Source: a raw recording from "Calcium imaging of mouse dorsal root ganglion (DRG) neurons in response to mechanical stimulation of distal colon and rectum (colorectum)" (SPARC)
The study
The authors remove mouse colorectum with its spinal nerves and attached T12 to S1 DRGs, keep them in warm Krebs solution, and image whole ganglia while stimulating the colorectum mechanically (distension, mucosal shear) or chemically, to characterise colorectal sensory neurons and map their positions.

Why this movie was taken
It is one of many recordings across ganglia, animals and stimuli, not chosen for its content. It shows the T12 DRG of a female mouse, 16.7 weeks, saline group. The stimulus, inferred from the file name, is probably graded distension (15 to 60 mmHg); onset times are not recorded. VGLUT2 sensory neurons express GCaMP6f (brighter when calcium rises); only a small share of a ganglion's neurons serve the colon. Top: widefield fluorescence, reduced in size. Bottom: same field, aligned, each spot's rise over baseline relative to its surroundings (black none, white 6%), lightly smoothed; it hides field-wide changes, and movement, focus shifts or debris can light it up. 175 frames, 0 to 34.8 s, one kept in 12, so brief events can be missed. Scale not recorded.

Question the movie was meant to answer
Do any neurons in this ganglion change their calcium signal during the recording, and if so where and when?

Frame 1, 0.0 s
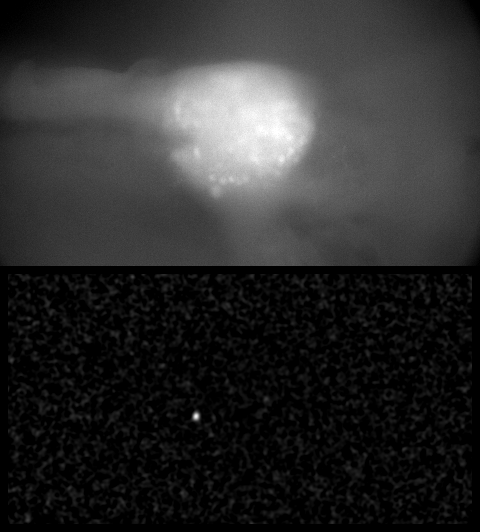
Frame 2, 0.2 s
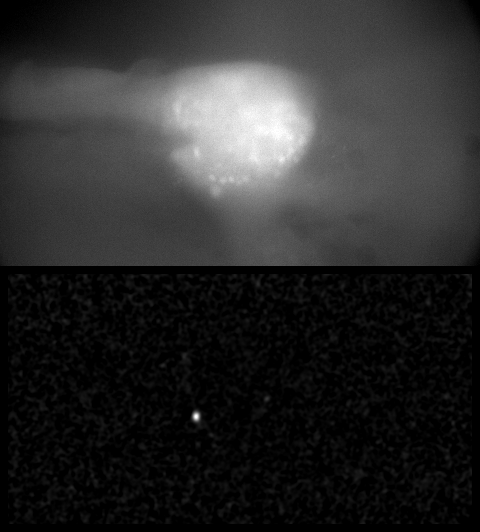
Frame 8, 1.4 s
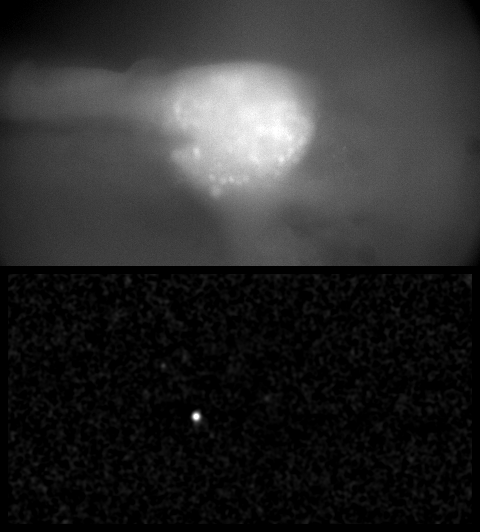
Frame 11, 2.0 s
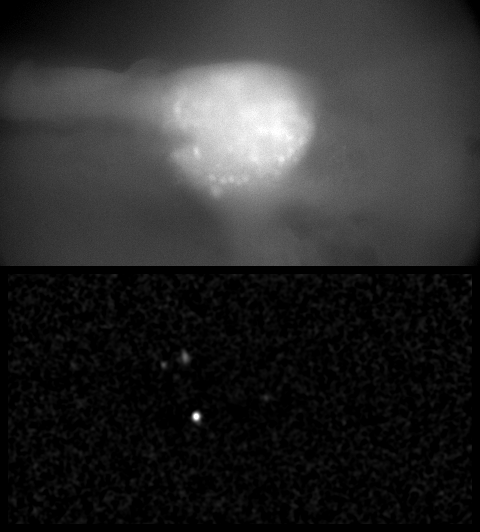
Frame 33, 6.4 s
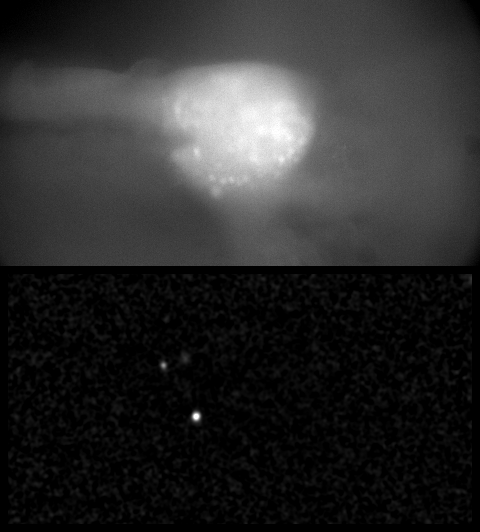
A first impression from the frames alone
A neuron active before any visible shift holds high calcium for at least 16 s, then switches off quickly and stays silent through the largest displacement. The frames show a near-saturated compact soma from 0.0 s, slow easing to 16.4 s, a steep fall from about 16.8 s with a small rebound near 19 s, and no return during the probable highest distension at 25.2 to 30.0 s. A slow plateau followed by a fall near GCaMP6f recovery speed suggests a change of state (firing stops) rather than simple clearance. It could be ongoing spontaneous discharge that ended by itself, adaptation, an injured axon near the cut root, a persistent calcium plateau without spikes, or silencing by stretch. Its activity in shear recordings argues against a distension-specific afferent. The display saturates, so the plateau needs raw traces.

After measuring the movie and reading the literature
A nerve cell already active falls silent
One sensory nerve cell in a mouse spinal ganglion was already bright with calcium when filming began, stayed bright for about 16 seconds, dimmed to its resting level within about 5 seconds, and did not brighten again during what was probably the strongest stretch of the gut; why it dimmed was not tested.

What caused this cell to fall silent is untested: no spikes were recorded or blocked, and no pressure trace or unstimulated film exists. What follows concerns 1 fall in 1 cell.

A T12 ganglion still wired to the colon contains one neuron, beside a notch at the ganglion edge, that is already bright when filming starts. The first-stage display saturated, so I measured the original fluorescence panel, which does not saturate at this cell. Signal climbs slightly in the first 1.5 s, sags slowly to 16.4 s, falls from about 16.6 s and reaches its lower level by about 21.5 s. A brief rebound at 19.2 s is well above noise. One smooth decay fits very badly. The spot keeps its place and width as it fades and the surround barely changes, so focus and movement are excluded. Keeping one frame in 12 hides spikes but cannot make this shape.

Ganglion displacement reveals steps starting at about 5.7, 12.1, 18.8 and 25.2 s, matching the authors' 5 s steps of 15 to 60 mmHg; pressure is inferred. The neuron was high before step 1, indifferent to steps 1 and 2, and dark through the largest.

The same cell waxes and wanes in 2 of 2 shear films, and is almost quiet in the other distension film despite nearly the same steps. Shear timing is unknown, so that activity could be evoked. Among 18 hand-picked cell-film traces from this ganglion, 2 start high and then switch off, and 10 have a bright spell of at least 7.5 s. The behaviour is therefore ordinary here.

The likeliest account, at about 55%, is ongoing firing that ended by itself. In a similar preparation calcium recovers 1 to 2 s after a spike and stays raised during fast firing. Against it, the plateau shows no more fluctuation than the quiet period, so firing would have to be too fast to resolve, near or above the roughly 5 Hz limit cited for colorectal afferents, or calcium was held up without spikes. Also against full indifference to distension, all 4 picked cells in the second distension film, this one included, have a late spell after the largest step ends. Adaptation to an earlier stimulus and light-onset activation remain possible. Silencing by stretch rests on one loose coincidence, and the rebound at the next step onset points the other way.

The source passages read classify evoked responses only. The nearest opened paper, PMC11017743, already images spontaneously active ganglion neurons, including in control mice. What remains is one more example, and a caution: normalising to the first seconds would misread such a cell as inhibited by distension.

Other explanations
1. Spike-free calcium plateau, store release or a non-neuronal signal (about 17%). For: smooth plateau without excess fluctuation. Against: compact soma-like spot, irregular waves in shear films. Needs a spike block; not runnable.
2. Response to an earlier unrecorded stimulus or pre-filling, then adaptation (about 12%). For: onset precedes the film; lyr1_2 cells brighten after the largest step. Against: 16 s of near-flat signal, no answer to stronger steps.
3. Light- or acquisition-onset activation (about 8%). For: this cell and two others in the film rise in the first 2 s, and it does slightly in lyr1_3. Against: no such rise in lyr2_3 or lyr1_2.
4. Silencing by stretch or its release (about 5%). For: fall begins near the presumed end of step 2 (about 17 s); the drop there is at the 9th percentile of all moments. Against: one event; no lasting effect at step 1 release; rebound coincides with step 3 onset.
5. Movement, focus, bleaching, saturation or frame selection (under 3%). Excluded by photometry on the unsaturated panel, steady spot position and width, and steady surround.
Not an alternative but a possible source of the preferred firing: ectopic discharge from cut axons or a damaged soma. Not testable here.

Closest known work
Nearest: PMC11017743 (opened in part): in vivo GCaMP imaging of spontaneously active L4 DRG neurons; about 10% predicted active in control mice, and most inflammation-induced activity was blocked by nerve lidocaine. Same: stimulus-unrelated calcium activity in DRG somata. Differs: somatic ganglion, in vivo, GCaMP6s, minutes-long records, block done. Left as new: only an example in an ex vivo T12 ganglion attached to colon, with the switch-off caught on film.
PMC6529466 (opened in part): spontaneous DRG activity within 2 min of cutting a neighbouring spinal nerve (139/291 cells against 0/288 at baseline). Supports cut-nerve activity as a source; no single-cell switch-off in the passages read.
PMC6513768 (opened in part): same lab, similar preparation; indicator kinetics. No result on spontaneous activity found with the search words used.
PMC3791392 (opened in part): maintained stretch gives continuous tetrodotoxin-sensitive discharge in rectal endings, none when slack; relevant to rival 2.
PMC6288476 (opened in part): review; splanchnic muscular afferents adapt faster than pelvic ones.
PMC12140901 (abstract only): clustered firing of neighbouring DRG neurons after nerve injury; here the neighbours' timing differs.

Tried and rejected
- Single exponential decay: rejected, BIC 453 against 121.
- Movement or focus as the cause: rejected by Gaussian fits and photometry with movement terms.
- Step-locked changes: none of 8 inferred step edges stands out from other moments (percentiles 9 to 90).
- Spike-like fluctuation on the plateau: looked for and not found, residual SD 0.91 against 0.99 late. By the same measure the shear film lyr2_3 gives 1.38. This goes against low-rate firing.
- lyr1_2 and lyr2_2 as simultaneous focal planes: rejected, step times differ by up to 0.4 s and the cell behaves differently.
- First automatic position in lyr1_2 was off by 7 px; re-measured.
- Prevalence in the two L6 films: not measurable this way.

